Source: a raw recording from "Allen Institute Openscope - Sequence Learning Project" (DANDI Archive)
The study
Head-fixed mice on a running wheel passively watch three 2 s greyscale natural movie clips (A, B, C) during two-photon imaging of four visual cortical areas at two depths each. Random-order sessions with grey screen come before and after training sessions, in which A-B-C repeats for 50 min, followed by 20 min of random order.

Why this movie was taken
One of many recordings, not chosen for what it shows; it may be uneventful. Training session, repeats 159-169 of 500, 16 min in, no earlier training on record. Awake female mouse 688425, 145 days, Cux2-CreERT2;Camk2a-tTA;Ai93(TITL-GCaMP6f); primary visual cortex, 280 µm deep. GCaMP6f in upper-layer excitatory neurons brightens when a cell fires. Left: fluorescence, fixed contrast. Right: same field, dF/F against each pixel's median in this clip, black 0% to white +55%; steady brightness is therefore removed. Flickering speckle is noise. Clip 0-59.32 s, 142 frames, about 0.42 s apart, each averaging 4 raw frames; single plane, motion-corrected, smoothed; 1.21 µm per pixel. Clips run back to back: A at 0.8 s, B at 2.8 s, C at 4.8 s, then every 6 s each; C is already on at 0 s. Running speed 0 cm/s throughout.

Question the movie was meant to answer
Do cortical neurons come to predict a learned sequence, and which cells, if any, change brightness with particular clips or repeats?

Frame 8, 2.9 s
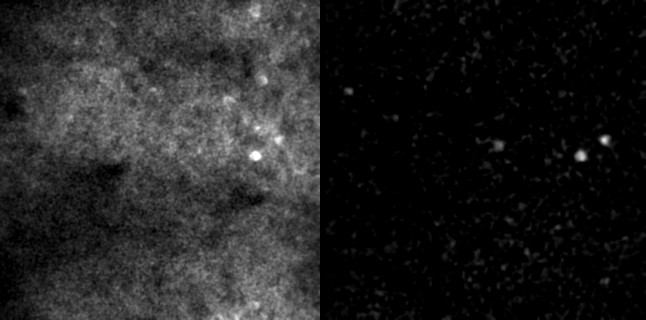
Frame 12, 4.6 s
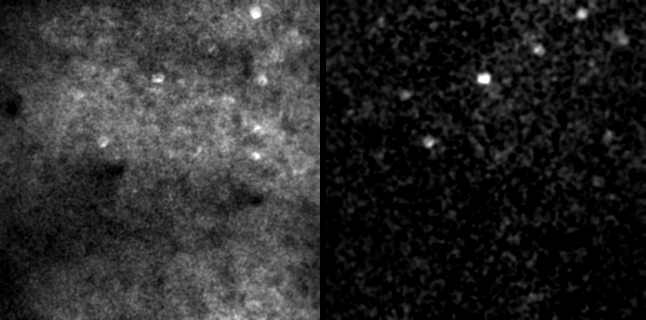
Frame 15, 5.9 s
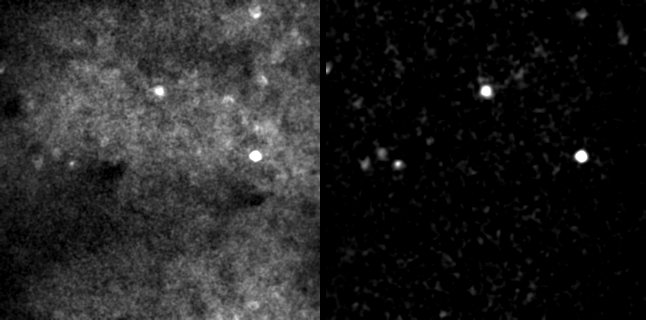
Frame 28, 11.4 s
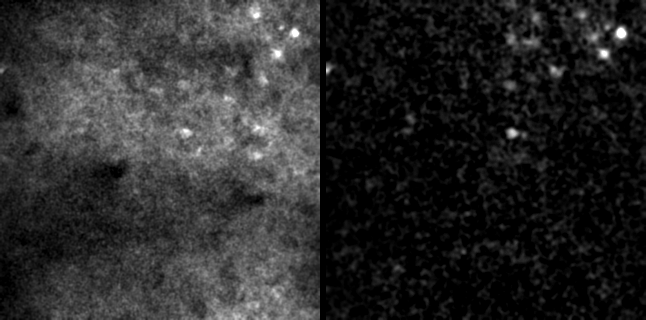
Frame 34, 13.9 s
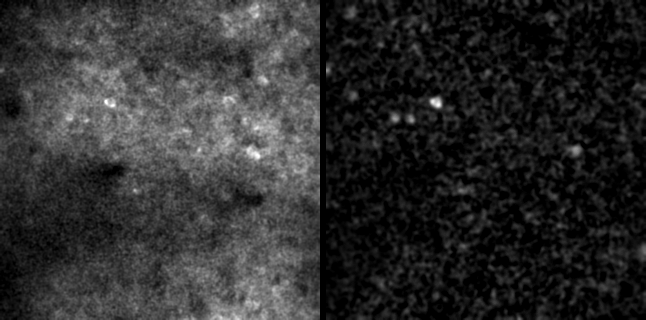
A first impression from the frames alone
A late-A neuron responds in six consecutive A clips, then in none of four. Seen: this soma brightens 1.6-2.0 s into each of the first six A clips with very variable amplitude (strong at 14.7 and 26.5 s, weak in others), then shows no late-A rise in the last four. The change falls near the population lull at about 34-35 s, yet the outer upper-right cell still fires around a B-to-C switch at 47.1 s, so the loss is not a silencing of every recurrent cell. Established: V1 movie responses can keep their timing while their strength varies. Inference: a cell-specific loss of gain, adaptation or onset of local inhibition. Image drive and anticipation of B remain inseparable in a fixed order, and a small axial shift that favours some cells over others is possible.

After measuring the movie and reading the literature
One V1 neuron: six answers, then four misses
In a resting mouse watching the same three film clips over and over, one visual-cortex neuron of 176 active spots brightened near the end of clip A six times running and then not in the next four, while activity across the field also fell.

What cannot be tested comes first: there are no eye, pupil or face data, no z-stack, and only ten of 500 repeats. The cause is therefore open.

The event is real. One of 176 active sites, a small soma near the centre, brightened 1.6-2.0 s into clip A in six of six early repeats, by 23-64%, and stayed within noise in the next four. All nine measurement settings agree, although the weakest response is only about three to four noise units. Shuffled timing gave any six-of-six site in 4 of 400 field-wide runs. That establishes the locked responses, not that the later silence is more than a run picked after the fact. Position, texture and resting brightness were steady; the soma is invisible at rest, so a very local focus change remains barely possible. Frame averaging and the median baseline cannot make this, but a 59-second excerpt can make a brief lull look like a lasting change.

The first reader's cell-specific loss is only partly supported. Field events fell by a third at that time and a second late-A site faded too. The cell's strength followed what the rest of the field did in the same half-second (rho 0.76, p 0.01), but not activity over the whole repeat (rho 0.38, p 0.28): it answered in the quietest repeat and failed in a busy one. This fits variation shared among cells tuned to that moment, through gain or gaze, better than a private loss or simple scaling of everything. The correlation rests on ten points and is uncorrected.

The next day the probable same soma was quiet for four repeats, active for four, then near noise. The evidence is mixed. Its peaks were tightly timed, but a hit-count test found no locking (p 0.43), and they fell inside B, about 1.4 s later than before. The active run overlapped a field-wide rise and running, and ended while the mouse still ran. It shows that the cell was probably not lost, not that the same response came back. Before training, in random order, one of seven A clips gave a small response, and the largest event fell around a grey onset. Grouping of responses into runs across four training movies was not established.

No paper on this dataset was found. The nearest opened work, PMC8397750, already describes precisely timed movie episodes with varying strength, and PMC10849505 reports drift within a session of ordered sequences. What remains is one clear single-cell example. All 500 repeats with eye tracking would decide.

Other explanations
1. Gaze or pupil change moving the receptive field off the effective image, about 17%. For: would remove late-A responses of two sites and spare others, and shift timing between days. Against: nothing measured; no eye data.
2. Chance run in a variable cell picked from 176, about 15%. For: post-hoc choice; clustering over cells not established. Against: the six locked hits are not chance (4 of 400 field runs); that does not test the four misses.
3. Stimulus-specific adaptation, about 5%. For: fixed repetition. Against: no monotonic decline, abrupt at about repeat 165 of 500; the probable same soma is active next day.
4. Local axial or focus loss, about 2%. Against: stable texture, shift and baseline. The dim resting soma leaves a small opening.
5. A cell-private loss through local inhibition, about 1%; not testable, and the second site argues against privacy.
Late-A drive against anticipation of B: inseparable in fixed order. On day 142 a single small response (29%, 4.4 MAD, faint footprint) was followed by C; too weak to decide.

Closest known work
Nearest: PMC8397750 (passages read; Xia 2021): mouse V1 L2/3 movie responses are precisely timed episodes, stochastic in strength across trials and unstable in gain across weeks, with shared latent gain factors. Same: locked timing, unstable strength. Left as new: one example of a six-on, four-off run within a minute; not a new principle.
PMC10849505 (passages read): passive ABCD sequences, V1 L2/3 two-photon; slow drift within a 30-min session. Differs: population decoding, gradual.
PMC9481246 (passages read): pupil and running explain part of changes in movie responses. Differs: population level.
PMC8397766 (passages read): drift over weeks; pupil size against movie response gain r=0.31. Differs: across sessions.
PMC7018721 (passages read): trial-variable cells and natural images. Differs: static images, no runs.
PMC10619982 (passages read): movie fields compared over even and odd trials. Differs: no runs.

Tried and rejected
Drift, focus, brightness step: rejected. ROI or neuropil choice and spill from the upper neighbour: rejected; events occur without it at 2.5, 8.4 and 14.7 s. Wholly private loss: weakened. Simple field-wide scaling: not supported, p=0.28 with repeats 6 and 9 opposed. Two-site ensemble stable across days: not supported. General clustering into runs: not established. Repeat of the same late-A run on day 146: not shown, since it peaks in B and fails the hit-count null.

